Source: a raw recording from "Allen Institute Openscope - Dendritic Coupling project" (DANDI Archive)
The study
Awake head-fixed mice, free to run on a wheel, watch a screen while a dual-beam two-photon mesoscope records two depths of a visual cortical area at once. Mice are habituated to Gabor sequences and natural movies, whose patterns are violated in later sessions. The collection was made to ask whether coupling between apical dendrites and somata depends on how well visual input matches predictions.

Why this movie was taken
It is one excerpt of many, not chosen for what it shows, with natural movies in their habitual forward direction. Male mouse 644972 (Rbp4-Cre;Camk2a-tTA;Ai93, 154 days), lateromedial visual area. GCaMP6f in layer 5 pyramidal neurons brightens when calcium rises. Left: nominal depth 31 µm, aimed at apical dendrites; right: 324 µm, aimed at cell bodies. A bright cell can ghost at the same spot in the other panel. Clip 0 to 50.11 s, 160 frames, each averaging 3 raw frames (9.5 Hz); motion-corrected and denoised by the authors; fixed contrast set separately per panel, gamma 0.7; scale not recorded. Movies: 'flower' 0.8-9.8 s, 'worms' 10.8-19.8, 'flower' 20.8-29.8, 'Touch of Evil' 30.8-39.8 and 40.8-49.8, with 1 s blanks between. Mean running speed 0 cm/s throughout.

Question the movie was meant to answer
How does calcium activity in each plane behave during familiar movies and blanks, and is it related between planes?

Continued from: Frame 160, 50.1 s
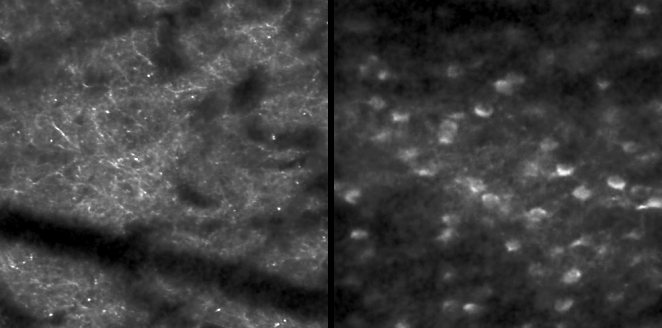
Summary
Layer 5 pyramidal neurons collect input through basal dendrites near the soma and apical tufts near the pia. Back-propagating and dendritic spikes can link these compartments, while tuft branches can also act locally. Here, somata fired in sparse, staggered bursts, inferred from fast GCaMP6f rises and slower decays, while many cells held steady. A right-central soma burst at 2.8 s; the elongated soma peaked at 7.9 and 14.5 s; the soma near the field's edge fired at 2.2, 19.5 and 22.1 s; the left soma and its process burst around 33 and 38 s. Another right-central soma saturated at 34.7 s, followed by its neighbour at 35.6 s.

Thick superficial neurites flared at 7.6, 13.9, 14.5, 34.7, 38.1, 46.3 and 47.9 s, each near some somatic rise, then usually dimmed within about a second. A separate beaded process, probably an axon, lit about a second after each movie began.

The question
Partly. Most activity during movies and blanks is sparse and unsynchronised; no more than about 7% of bright deep sites rose in any one frame, and none of the onsets or offsets recruited the population. The beaded process is the exception, peaking near 1.9, 11.7, 22.1 and 42.2 s and faintly near 32.3 s. Otherwise, the two showings of 'flower', and of 'Touch of Evil', resembled each other no more than when shifted in time, although one repeat cannot measure reliability.

The planes are related in time: sites tended to brighten together across planes more than expected from shifted recordings. Part of this may be a faint field-wide brightening shared by both planes, near 2.8, 7.6 and 14.2 s. It scales with local brightness, so a change in light or collection could explain it as well as neuropil activity. No branch is traced to a soma, so coupling within cells is unresolved. In traced layer 5 neurons of primary visual cortex, almost all tuft events had a somatic partner while about 40% of somatic events faded before the tuft (PMC6974354). The unpartnered somatic bursts here at 29.3 and 49.5 s fit that asymmetry, as well as tufts outside the plane. Without violated sequences, dependence on prediction is untested.

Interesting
1. The beaded process responded 0.9-1.6 s after all five onsets, across three movies, but also weakly at 14.2 and 39.4 s. Its even beads along a long arc suggest one axon, perhaps feedback from another area. The edge soma joined it only in the two 'flower' showings. I am fairly confident of the onset timing but not of the cause or identity; average many onsets, vary the blank length, and image axons labelled from known areas.

2. Distant partners recurred. A far-margin neurite brightened with the left soma at 33 and 37-38 s, and neurites at one place by the side margin flared with the same deep cell at 25 and 47 s, over half a field away. This could mean shared input to separate cells. Confidence is low with two events each; compare longer recordings with time-shifted controls, and trace both in a volume stack.

3. Superficial calcium often faded before somatic calcium (8.2, 35.3 and 48.5 s). Thin branches clear calcium faster in other work (PMC6974354), but somata may also keep spiking after tuft events end. I am fairly confident of the order but not the cause, because partners are unproven and some somata clipped. Compare unclipped decay in traced cells, with somatic voltage recording.

4. A row of puncta by the side margin lit as a unit at 6.0, 16.4 and 41.3 s, without a matching soma or a fixed relation to the movies. It could be one axon's boutons or clustered spines on one dendrite; sparse labelling or bouton-targeted GCaMP would distinguish them.

